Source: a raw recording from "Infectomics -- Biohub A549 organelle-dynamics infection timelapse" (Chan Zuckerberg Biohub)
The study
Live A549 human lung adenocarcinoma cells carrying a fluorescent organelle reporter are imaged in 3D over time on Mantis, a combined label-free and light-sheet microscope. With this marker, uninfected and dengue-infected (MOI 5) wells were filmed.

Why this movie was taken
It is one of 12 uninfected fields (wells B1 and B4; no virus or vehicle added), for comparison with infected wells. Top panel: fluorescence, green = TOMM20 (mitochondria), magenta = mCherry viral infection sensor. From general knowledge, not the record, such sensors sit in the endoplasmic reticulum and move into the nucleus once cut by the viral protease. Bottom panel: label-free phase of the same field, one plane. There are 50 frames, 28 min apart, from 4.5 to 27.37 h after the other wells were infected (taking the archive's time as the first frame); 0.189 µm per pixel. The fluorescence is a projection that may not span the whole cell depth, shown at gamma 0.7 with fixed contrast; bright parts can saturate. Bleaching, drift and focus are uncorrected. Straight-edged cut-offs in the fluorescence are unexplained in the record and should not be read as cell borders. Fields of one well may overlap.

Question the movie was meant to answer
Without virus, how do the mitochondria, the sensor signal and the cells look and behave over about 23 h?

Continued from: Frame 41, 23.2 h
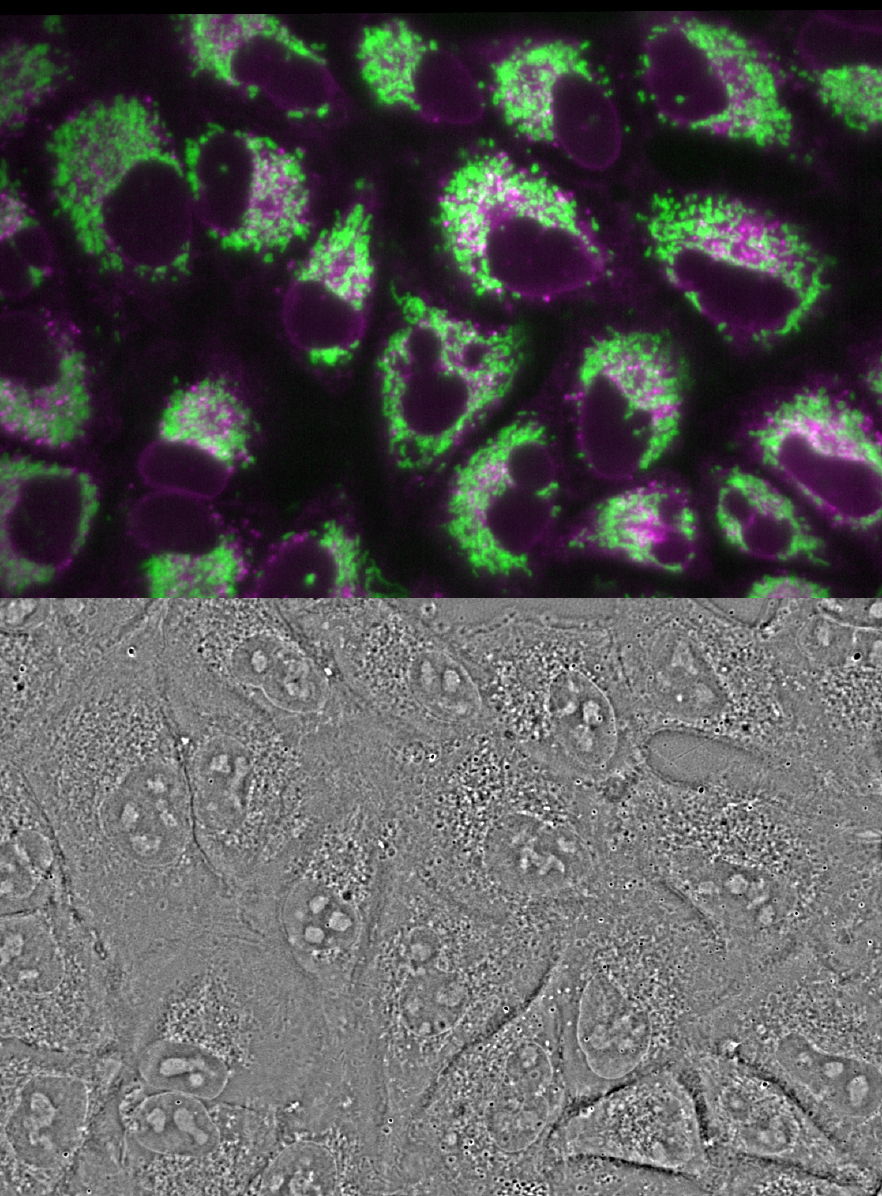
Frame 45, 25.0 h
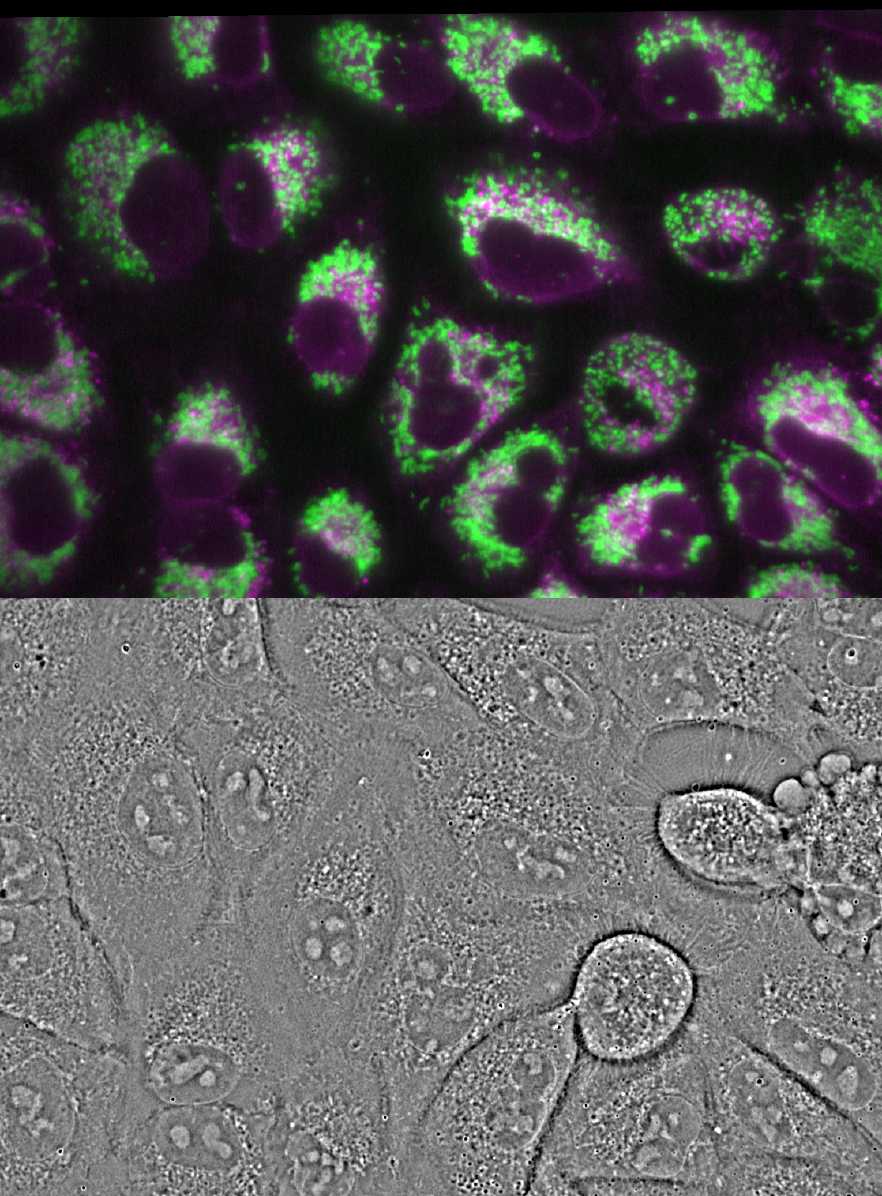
Two neighbouring cells probably enter mitosis together, since each rounds up within the last 28 min and its mitochondria go from a network beside the nucleus to short, scattered pieces. In the cell right of centre, now a sphere about 22 µm across, mitochondria surround an irregular dark core, as expected of condensed chromosomes before anaphase. The cell bordering the oval hole also pulls in, leaving retraction fibres and a wider opening. It had just been pressed by an arriving neighbour, so contact-driven contraction remains possible.

That neighbour enters from the right edge thick and then blebs heavily. It still shows a small, apparently nucleolated nucleus with a thin sensor rim and dim, diffuse TOMM20, partly because it lies out of focus. Forceful blebbing motility fits, but early death is not excluded.

The 22.2 h daughters have now flattened, and their compartmented nuclei become broader and more continuous, supporting post-mitotic remodelling. Crowding therefore slowed respreading without preventing it. Interphase nuclei stay dim in sensor.

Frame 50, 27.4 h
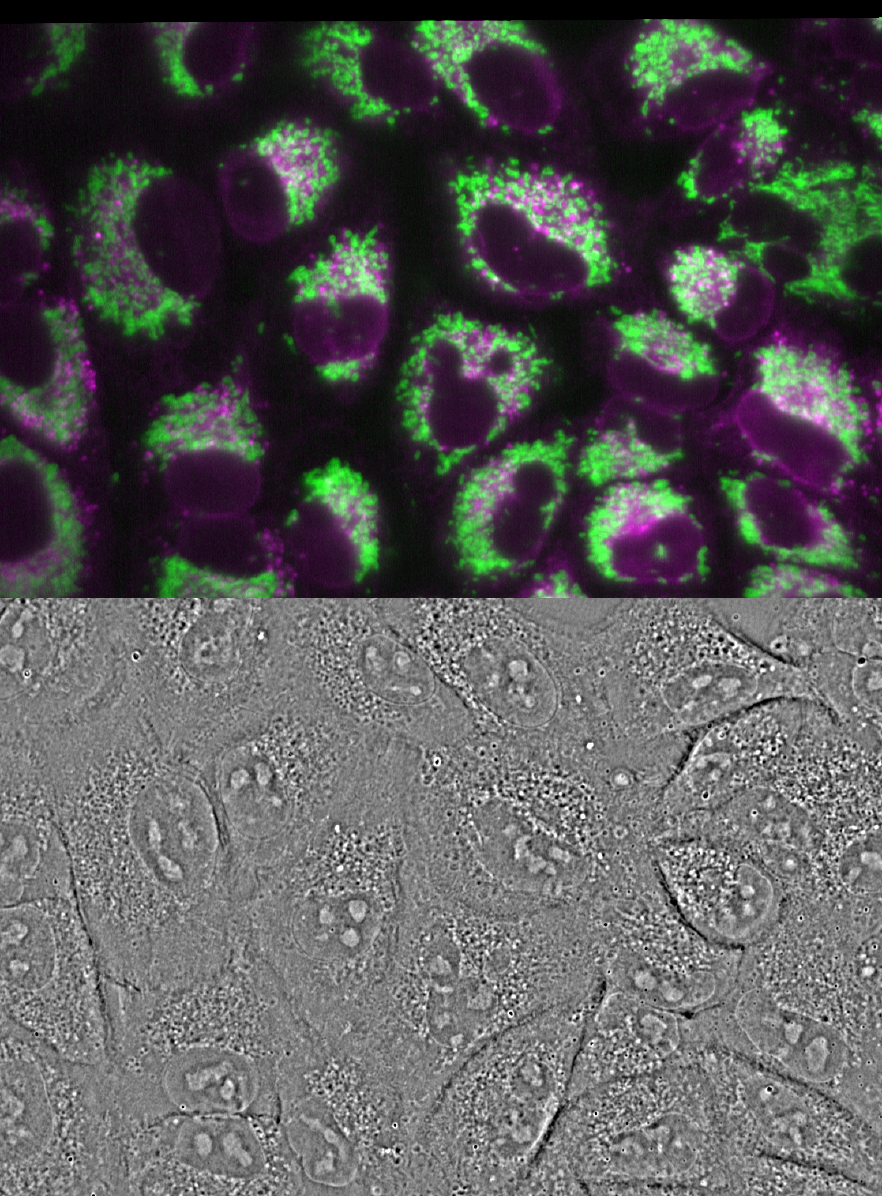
Both rounded cells divide, so contraction caused by contact no longer explains the one beside the oval hole. By 25.5 h the cell right of centre has become two smaller, blebbing bodies, probably because cortical tension squeezes the poles during cytokinesis. The hole-bordering cell forms two separate daughters by 26.0 h. Nuclei with thin sensor rims are clear by about 26.4 h, as the envelope and ER re-form. Mitochondria regather on one side; in the central pair they end away from the sister, perhaps following centrosomes left at the spindle poles.

The upper hole-side daughter and its neighbours spread over the hole, restoring the sheet, while its sister stays compact and thick-edged.

The blebbing neighbour recovers, arguing against death: from 26.0 h it flattens, and long TOMM20-marked filaments spread around several dark areas, at least two nuclear-looking. It may be multinucleate, or two cells overlapping. It resembles the filamentous cell that left by 22.7 h.

Without virus, division, retraction and blebbing reshape mitochondria reversibly, while interphase nuclei remain dim in sensor.

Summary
A549 cells keep remodelling their cytoskeleton to crawl, spread and divide, and their mitochondria follow. At 4.5 h the culture is sparse. By 10.6 h cells migrate along neighbours' edges, usually with mitochondria ahead of the nucleus, a layout they reset when they reverse (12.4-14.8 h). Division and arrivals fill the gaps: open space is nearly covered by 21.3 h, reopens at upper right, and is restored to a crowded sheet by 27.4 h.

Seven divisions are well supported, first split at about 8.7, 11.5, 16.6, 18.0, 22.2, 25.5 and 26.0 h. Three more at the field edges are probable (10.6-11.0, 12.9 and 22.2 h). In the best-resolved ones, cells round up on retraction fibres, mitochondria become short and scattered, and both daughters regather them, usually beside the nucleus, within about an hour. In other cells this involves DRP1-driven fission, then refusion from telophase onward (PMC8595210), which this movie does not test. The sensor lies around nuclei and in puncta, possibly lysosomal. No cell death was confirmed; the heavily blebbing cell at 25.0 h later flattened.

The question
The movie answers clearly for this field. Without virus, interphase mitochondria form perinuclear networks that change with migration, spreading and division (10.6, 14.8, 19.4 and 27.4 h). Rounding, blebbing and scattered mitochondria can be normal and reversible (17.6-18.0, 25.0-27.4 h). Nuclei stay dimmer in sensor than the surrounding cytoplasm: the median nuclear-to-perinuclear ratio is 0.66 before 10 h and 0.41-0.45 afterwards, with no rise, and two other fields of the same well also stay at about 0.4-0.6. In one dengue-infected field the same measure climbs from about 0.5 to 1.5 by 10-15 h and 2.5 by 16-21 h, so a real shift would have been detected; in other work an ER-anchored reporter of this type begins entering nuclei about 8 h after dengue infection (PMC9640912). The faint nuclear haze is no stronger in recent daughters than in neighbours (9.6 h). The 4.5 h frame, in which sensor in its lower part is displaced by about 12 µm, is a poor baseline. One field cannot give well-to-well variation, and mitochondria were not compared with infected cells.

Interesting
1. Some nuclei are compartmented. The 11.5 h right daughter has sensor-lined partitions at 12.4-16.6 h that then merge into one waisted body, while the cell left of the gap keeps one large and smaller sensor-rimmed compartments from 12.9 h to the end, and its right-hand neighbour has two. Lobed nuclei or micronuclei from chromosome missegregation could explain this; compartments are likely, their cause uncertain. Test with a DNA and lamin label in 3D, following cells through mitosis.

2. Sensor was shared unequally at 11.5 h (at least 2.3-fold, against 1.2-fold for TOMM20), less so at 22.2 h (1.4-fold against 1.2-fold), and nearly equally at 18.0 h (1.2-fold). If lysosomal, daughters may inherit different degradative loads. Confidence is low, because projection and focus could contribute. Test with a lysosome dye, measuring whole-volume signal in sister pairs.

3. One cell, possibly multinucleate, forms unusually long TOMM20-marked filaments after heavy blebbing (25.0-27.4 h), resembling a cell that left by 22.7 h. Both have less than half the sensor signal of other cells over their mitochondria, which strengthens the match and suggests a low-expressing cell. Long filaments could reflect more fusion, or simply thin, wide spreading. The difference is clear, its cause is not. Test with photoactivatable matrix protein to measure fusion, a DNA label, and a wider field for tracking.

